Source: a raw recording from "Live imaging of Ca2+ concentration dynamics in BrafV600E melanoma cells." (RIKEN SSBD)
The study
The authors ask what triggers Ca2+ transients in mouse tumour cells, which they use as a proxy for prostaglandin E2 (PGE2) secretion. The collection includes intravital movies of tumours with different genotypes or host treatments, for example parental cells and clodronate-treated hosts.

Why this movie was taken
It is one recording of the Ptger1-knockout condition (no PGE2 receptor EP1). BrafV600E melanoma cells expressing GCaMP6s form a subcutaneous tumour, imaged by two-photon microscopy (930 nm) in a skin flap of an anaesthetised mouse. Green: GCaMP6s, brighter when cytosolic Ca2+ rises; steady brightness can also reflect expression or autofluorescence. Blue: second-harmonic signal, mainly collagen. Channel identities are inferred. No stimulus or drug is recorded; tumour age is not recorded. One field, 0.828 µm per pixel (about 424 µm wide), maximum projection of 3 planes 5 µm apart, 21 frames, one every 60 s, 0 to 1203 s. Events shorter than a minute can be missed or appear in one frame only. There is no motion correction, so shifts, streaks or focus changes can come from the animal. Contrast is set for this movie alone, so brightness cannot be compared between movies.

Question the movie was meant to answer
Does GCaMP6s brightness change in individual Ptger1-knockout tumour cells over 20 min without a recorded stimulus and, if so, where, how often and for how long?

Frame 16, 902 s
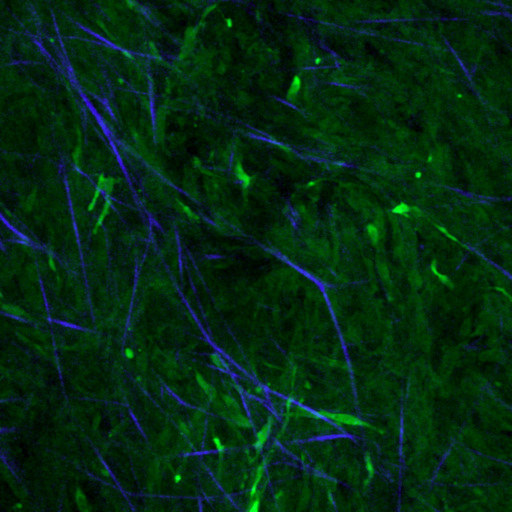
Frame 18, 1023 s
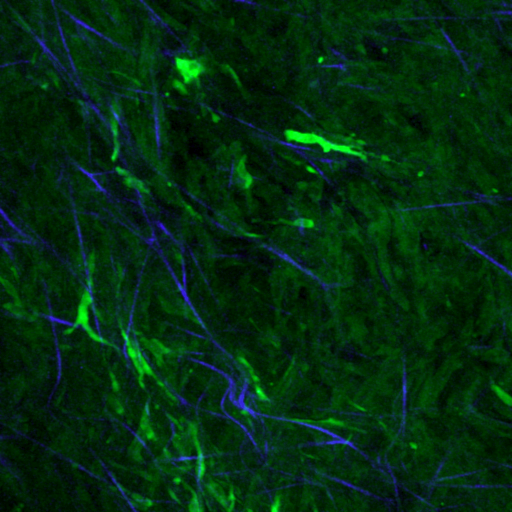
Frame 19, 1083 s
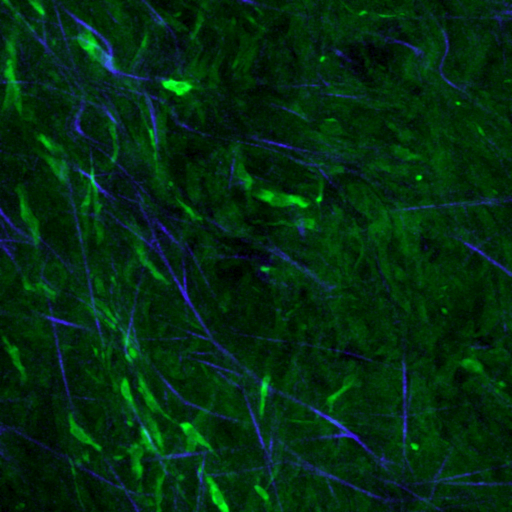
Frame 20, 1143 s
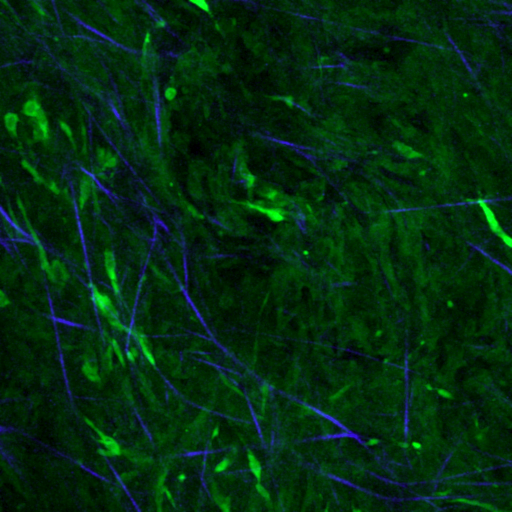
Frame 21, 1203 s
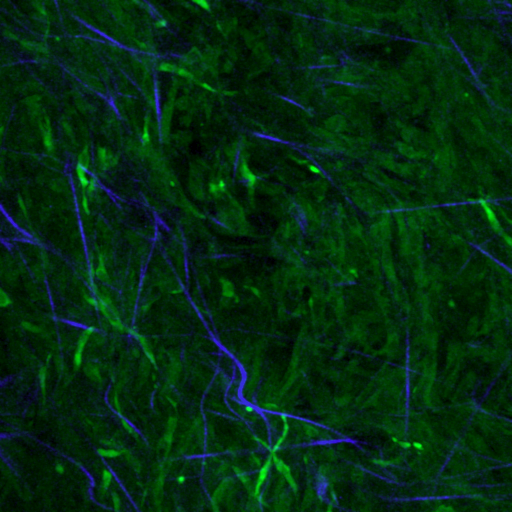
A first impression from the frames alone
Late activity appears to relocate from the lower crossing to the left-hand fibres and then upward. Bright cells are concentrated around the lower crossing at 842 to 962 s, among the lower-left fibres at 1023 to 1083 s, and higher on the left by 1143 s. This could be a slow, patchy recruitment of cells, by ATP or another local mediator or by strain carried along the matrix, too slow and discontinuous to look like a classical wave. A serious caveat is that fibres on the right, including the long arm below the fork, are exchanged for others between 962 and 1023 s, so a depth change coincides with the onset. In favour of a true change, a broadly similar left-hand fibre pattern was present around 541 to 602 s with few bright cells.

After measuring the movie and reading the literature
A brief regional calcium surge, no clear direction
In one tumour, many bright cells appeared on the left of the view for about four minutes, probably a real shared calcium rise though a small change of depth could explain much of it, and they did not show the reported upward movement.

Said first: the decisive test, matching single raw planes, could not be run, because only maximum projections of three planes are available. Such a projection can keep the same fibres while one of its planes is replaced, so it could have produced part of this finding.

What is seen is a real increase of bright regions on the left. They number 13, 20, 15 and 17 in frames 18-21, against 1-7 in five earlier frames with matching left collagen. Of the 48 regions bright in frames 18-20, 44 were dim at the same place in frame 16, and 29 were dim again one frame later.

Is this calcium or depth? The right-hand collagen does change between frames 17 and 18. On the left, collagen in the five earlier frames correlates with frame 20 at 0.66-0.77, and dim-cell outlines match frame 16 to frame 20 (0.63) nearly as well as frame 20 matches its neighbours (0.65-0.68); frames 18 and 19 match frame 16 less well (0.52, 0.47). Only six of twelve tiles match well. In those six, bright area rises from 179-421 px to 1952, 1579 and 1108 px in frames 18-20, but the best-matched pair, frames 16 and 20, goes only from 3 to 4 regions, and 11 of 15 regions in frame 20 lie in the other tiles. I therefore favour a real, short, regional calcium rise, at about even odds, with a small depth change as the main rival.

The described path is not supported. Onset times show no upward order (rho near zero at three thresholds); a march of 50 um/min would have been seen, one of 17-33 um/min could be missed. Onsets do shift left from frame 15 to 20 (rho about -0.5, merged p<=0.004), but the direction was chosen after looking, the outer left is the less well matched part, and a search over windows and directions is not significant (p=0.32 and 0.075). A direction-free scan from frame 9 finds a left-centre cluster (21 onsets against 9.6, p=0.010); clustering within frames 18-21 is absent.

None of four other movies shows a comparable episode, but none is an EP1 knockout, so nothing follows about EP1.

The cause is untested: ATP, a prostanoid, a shared vessel or strain were not measured. The nearest paper opened, PMC10945702, says calcium transients are frequent in melanoma tissue. Only the regional bunching would be new. The likely source paper could not be read.

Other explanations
1. Small change of depth or tilt that brings other, already active cells into the projection (about 35%). For: right-hand collagen is exchanged at f17-18 (match 0.49); f17 is streaked; 11 of 15 regions in f20 and 13 of 20 in f19 lie in less well matched tiles; a maximum projection can keep the same fibres while one of three planes is replaced. Against: well-matched tiles also brighten (e.g. y60 x120, texture 0.78, 17 px at f16 to 642 at f18), and 29 of 48 regions were dim again one frame later, as transients would be.
2. Chance bunching of independent transients (about 15%). For: Knox in f18-21 not significant (p 0.29-0.89); only one episode. Against: scan p=0.010.
3. Directed recruitment by ATP or another mediator, a special case of the best explanation (about 8%). For: leftward onset order in f15-20 and f17-20. Against: no upward order, none in merged f18-21, not significant after the search over windows and directions.
4. Strain carried along fibres: not testable. The row-wobble measure is not raised in f18-20, but it failed to mark visibly streaked frames, so it is no evidence either way.
5. Display or gain change: unlikely; right-hand median green is flat over f16-21 (53.5-55.5) while the left rises from 40.1 to 45.6. That left rise also fits a depth change.
6. Sideways drift: about 20-30 px over the movie, about 5 px after f16.

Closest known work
Nearest opened: PMC10945702 (passages; eLife 2024, same group). Same - says Ca2+ transients are frequently observed in melanoma tissue (citing Konishi 2021), and that Ca2+ transients trigger PGE2 discharge which spreads PKA activation in MDCK cells and mouse epidermis. Differs - that spread was not seen in melanoma, the spreading signal is PKA, and no regional Ca2+ surge in a tumour appears in the passages read. What would be left as new is only the regional, minutes-long bunching, in one movie.
PMC11496778 (passages): PGE2 from single stimulated cells in culture.
PMC4359305 (passages): Ca2+ imaging in tumours in a skinfold chamber, evoked by photodynamic therapy.
PMC7383902 (passages): review; the passages returned do not describe tumour Ca2+ surges.
PMC5553643 (not opened, abstract only): ATP/ADP-mediated Ca2+ waves among cultured microglia after mechanical stimulation; a lead for the mechanism only.

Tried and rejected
Upward march: no correlation at any threshold, with a stated detection limit. Whole-movie Knox clustering (ratio up to 2.0, p=0.0005): not used, because sections change through the movie; it falls to 1.1-1.6 in f9-21, is not significant in f9-16 and is gone in f18-21. The strongest whole-movie scan hit (upper right, f2-5, p=0.002) is elsewhere, in badly matched frames. Leftward order: nominally strong (angle-searched p=0.0005 for f15-20, x<330), but p=0.44 for f18-21 and lost in the search over windows. Row-wobble as a motion measure: failed. 'Dim in all earlier matched frames' for f9 (0 of 7) is meaningless, as f9 has no earlier matched frame and was compared with itself. My first draft put the real surge at 65%; the tile count in a check lowered it to 50%.

